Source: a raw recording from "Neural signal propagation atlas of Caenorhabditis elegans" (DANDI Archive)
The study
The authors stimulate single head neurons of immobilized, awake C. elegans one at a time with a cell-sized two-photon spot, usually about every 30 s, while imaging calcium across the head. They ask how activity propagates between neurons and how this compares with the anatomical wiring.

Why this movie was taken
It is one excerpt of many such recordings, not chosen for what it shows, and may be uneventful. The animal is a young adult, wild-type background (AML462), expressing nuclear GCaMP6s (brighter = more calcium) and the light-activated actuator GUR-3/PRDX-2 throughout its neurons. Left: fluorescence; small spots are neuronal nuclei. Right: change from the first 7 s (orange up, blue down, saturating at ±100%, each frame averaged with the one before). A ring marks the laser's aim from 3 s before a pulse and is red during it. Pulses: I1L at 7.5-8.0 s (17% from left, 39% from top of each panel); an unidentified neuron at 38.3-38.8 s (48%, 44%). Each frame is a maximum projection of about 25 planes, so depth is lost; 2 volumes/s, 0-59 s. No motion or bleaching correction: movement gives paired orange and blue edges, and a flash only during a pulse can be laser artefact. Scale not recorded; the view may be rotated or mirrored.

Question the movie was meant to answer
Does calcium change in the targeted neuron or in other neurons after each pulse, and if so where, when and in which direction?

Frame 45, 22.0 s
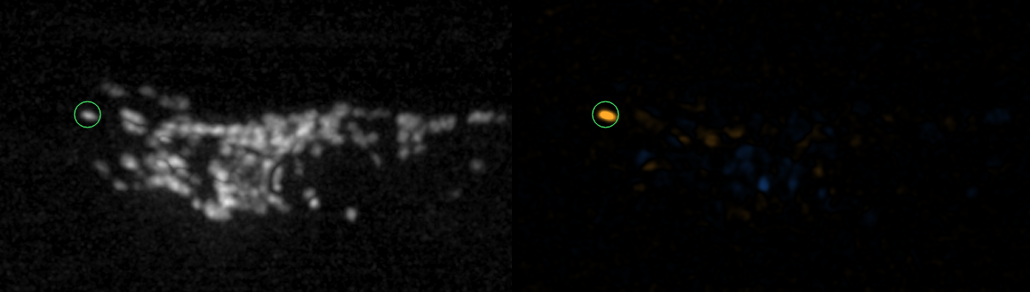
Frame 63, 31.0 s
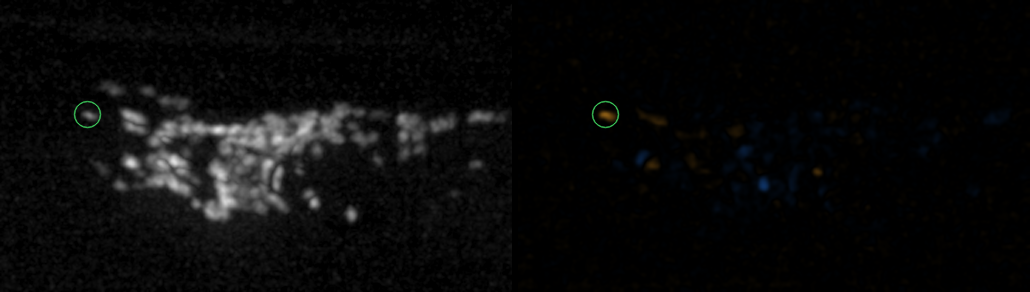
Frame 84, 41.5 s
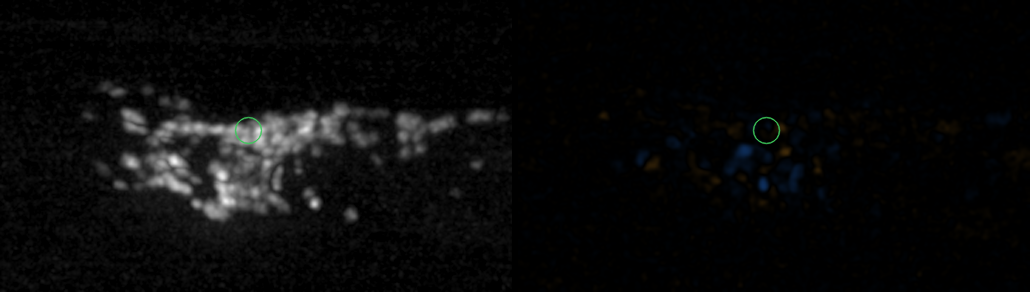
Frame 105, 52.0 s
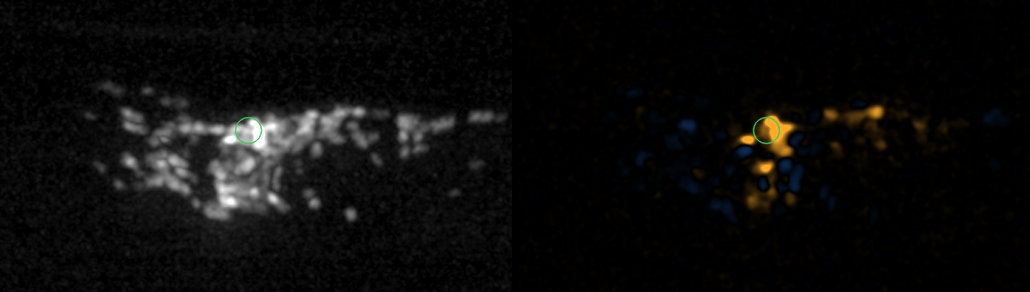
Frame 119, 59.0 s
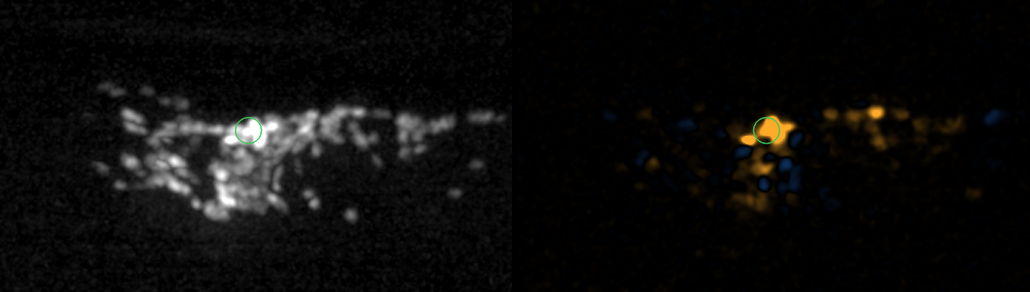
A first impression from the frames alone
Several separated central neurons switch on almost together about 3 s after the second pulse, then recover at different rates. Seen: the only light-locked change is a weak flash at about 38.5 s, and nothing comparable follows at 40.0 s. At 41.5-42.0 s weak gains appear at the first responder, the posterior edge of the aim point, one deeper nucleus and a patch deeper still. The first responder saturates by 43.0-43.5 s and loses most of its gain by 55.5-59.0 s. The deeper nucleus peaks around 47-50 s and declines, while the posterior-edge group stays saturated. Inference: near-simultaneous onset in cells separated by unchanged or dim nuclei fits shared recruitment, or a network event triggered or coincident at that moment, better than graded light spread. The transient and sustained cells would then differ in adaptation or feedback. The roughly 3 s latency resembles I1L's own 2 s latency, so direct actuator activation of several cells at different depths remains possible.

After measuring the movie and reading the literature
Many neurons switch on after one light pulse
About 1-4 seconds after a laser pulse aimed at one worm neuron, six measured spots including the one hit began to brighten within a few seconds of each other, and about ten of 63 nuclei ended up over 50% brighter, some only briefly and others until the recording stopped, but one trial cannot show whether the pulse caused it.

What cannot be settled comes first. Whether the pulse caused this event needs repeats on the same cell, whether light reached several cells needs the unprojected planes, and which circuit it is needs identities. None is in this excerpt, and the one test of the motor-command reading that I could run came out against it: nuclei falling by more than a quarter are no more common across the event than across an equal quiet interval (5 against 3 of 63).

What is seen is solid. After the second pulse, 10 of 63 nuclei gain more than 50%, against 0 or 1 in quiet comparisons, in a recording stable to under half a pixel. Six of the twelve spots followed, including the aimed-at spot, begin within about 2.5 s of each other, roughly 1-4 s after pulse onset; one more starts later, and the posterior row becomes detectable only at 44-46.5 s, with uncertain starts. Recovery then diverges: the first responder falls from about 3.0 to 0.56 dF/F and a third nucleus almost to baseline, while four of four unclipped posterior cells stay high. The first reader's description therefore holds. Its claim of saturation next to the aim does not add information, because the display clips there.

I first concluded that the aimed-at spot rose two seconds after its neighbours. That was wrong. The spot loses about 40% of its light at the pulse, probably by bleaching, and measured from that lower level it starts with the others. So it neither leads nor follows, and the direction of any spread is unknown.

Pulse-triggered recruitment is the preferred reading, about 60%. The delay resembles that of I1L in the same movie, onset is unrelated to distance from the aim, and the authors show that their spot is confined. In five of six movies step-ups are commoner after pulses, but one of those moves and also steps up without pulses, and only one other movie shows a clear group response. Coincident spontaneous activity stays at about 25%, direct activation of several cells at about 12%.

The maximum projection could merge cells at different depths, including at the aim, and the display ceiling flattens plateaus; neither can create the rise itself. The short excerpt hides how often such events happen unprompted.

The source paper already reports that one pulse can recruit several neurons with variable time courses, and sustained states reaching the nerve cord are known in immobilized worms (PMC7014571). This is one unidentified, unrepeated example.

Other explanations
1. Spontaneous brain-state change coinciding with the pulse, about 25%. For: command cycles of about 0.05 Hz in immobilized worms (PMC7014571); posterior cells join and stay up; the target does not lead. Against: nothing comparable in the 38 s before.

2. Direct actuator activation of several cells, by depth overlap or scatter, about 12%. For: onsets of the target, A and D are indistinguishable; GUR-3 is thought to use second messengers, so a shared delay is possible. Against: flash and drop are local to the aim; A, B and C lie 29-61 px away, outside the ring; no relation of onset to distance; the authors report no activation at a 4 um axial offset and no response in most close neighbours. Depth cannot be checked here.

3. Movement, focus or display artefact, under 3%: stable, up to threefold, present in raw fluorescence.

Drop at the aim: bleaching or photoswitching of the indicator in the hit nucleus preferred, inhibition not excluded; a drop of about 0.35 occurs at 2 of 11 pulses, so it is not routine.

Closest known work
Nearest: PMC10632145 (opened, passages): same strain and method, one pulse recruiting several neurons with variable time courses; it reports identified pairs averaged over trials. Left as new: only this single unidentified example.
PMC7014571 (opened, passages): command cycle in immobilized worms reaching the nerve cord; similar sustained recruitment, but spontaneous, identified and with opposed cells, which I could not show.
PMC11228852 (opened): TWISP; AIYL stimulation drives AIML and AIMR without direct synapses; GUR-3 mechanism discussed; other cells.
PMC13661047 (opened, passages): AVA, RME and SMD clusters responding tens of seconds after bacterial stimuli; sensory and slower.

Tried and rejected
Target rising 2 s after its neighbours (my first reading): withdrawn, caused by using the pre-drop baseline. Reciprocal falls as evidence of a command switch: withdrawn, 5 v 3 of 63, although no general dark halo was found. Onset later with distance (rho 0.55, p = 0.06): gone with the corrected baseline (rho -0.14). First event counter smeared onsets; its successor missed other4, revised in a check. Drop at the aim as routine: 2 of 11. Searches found nothing closer.

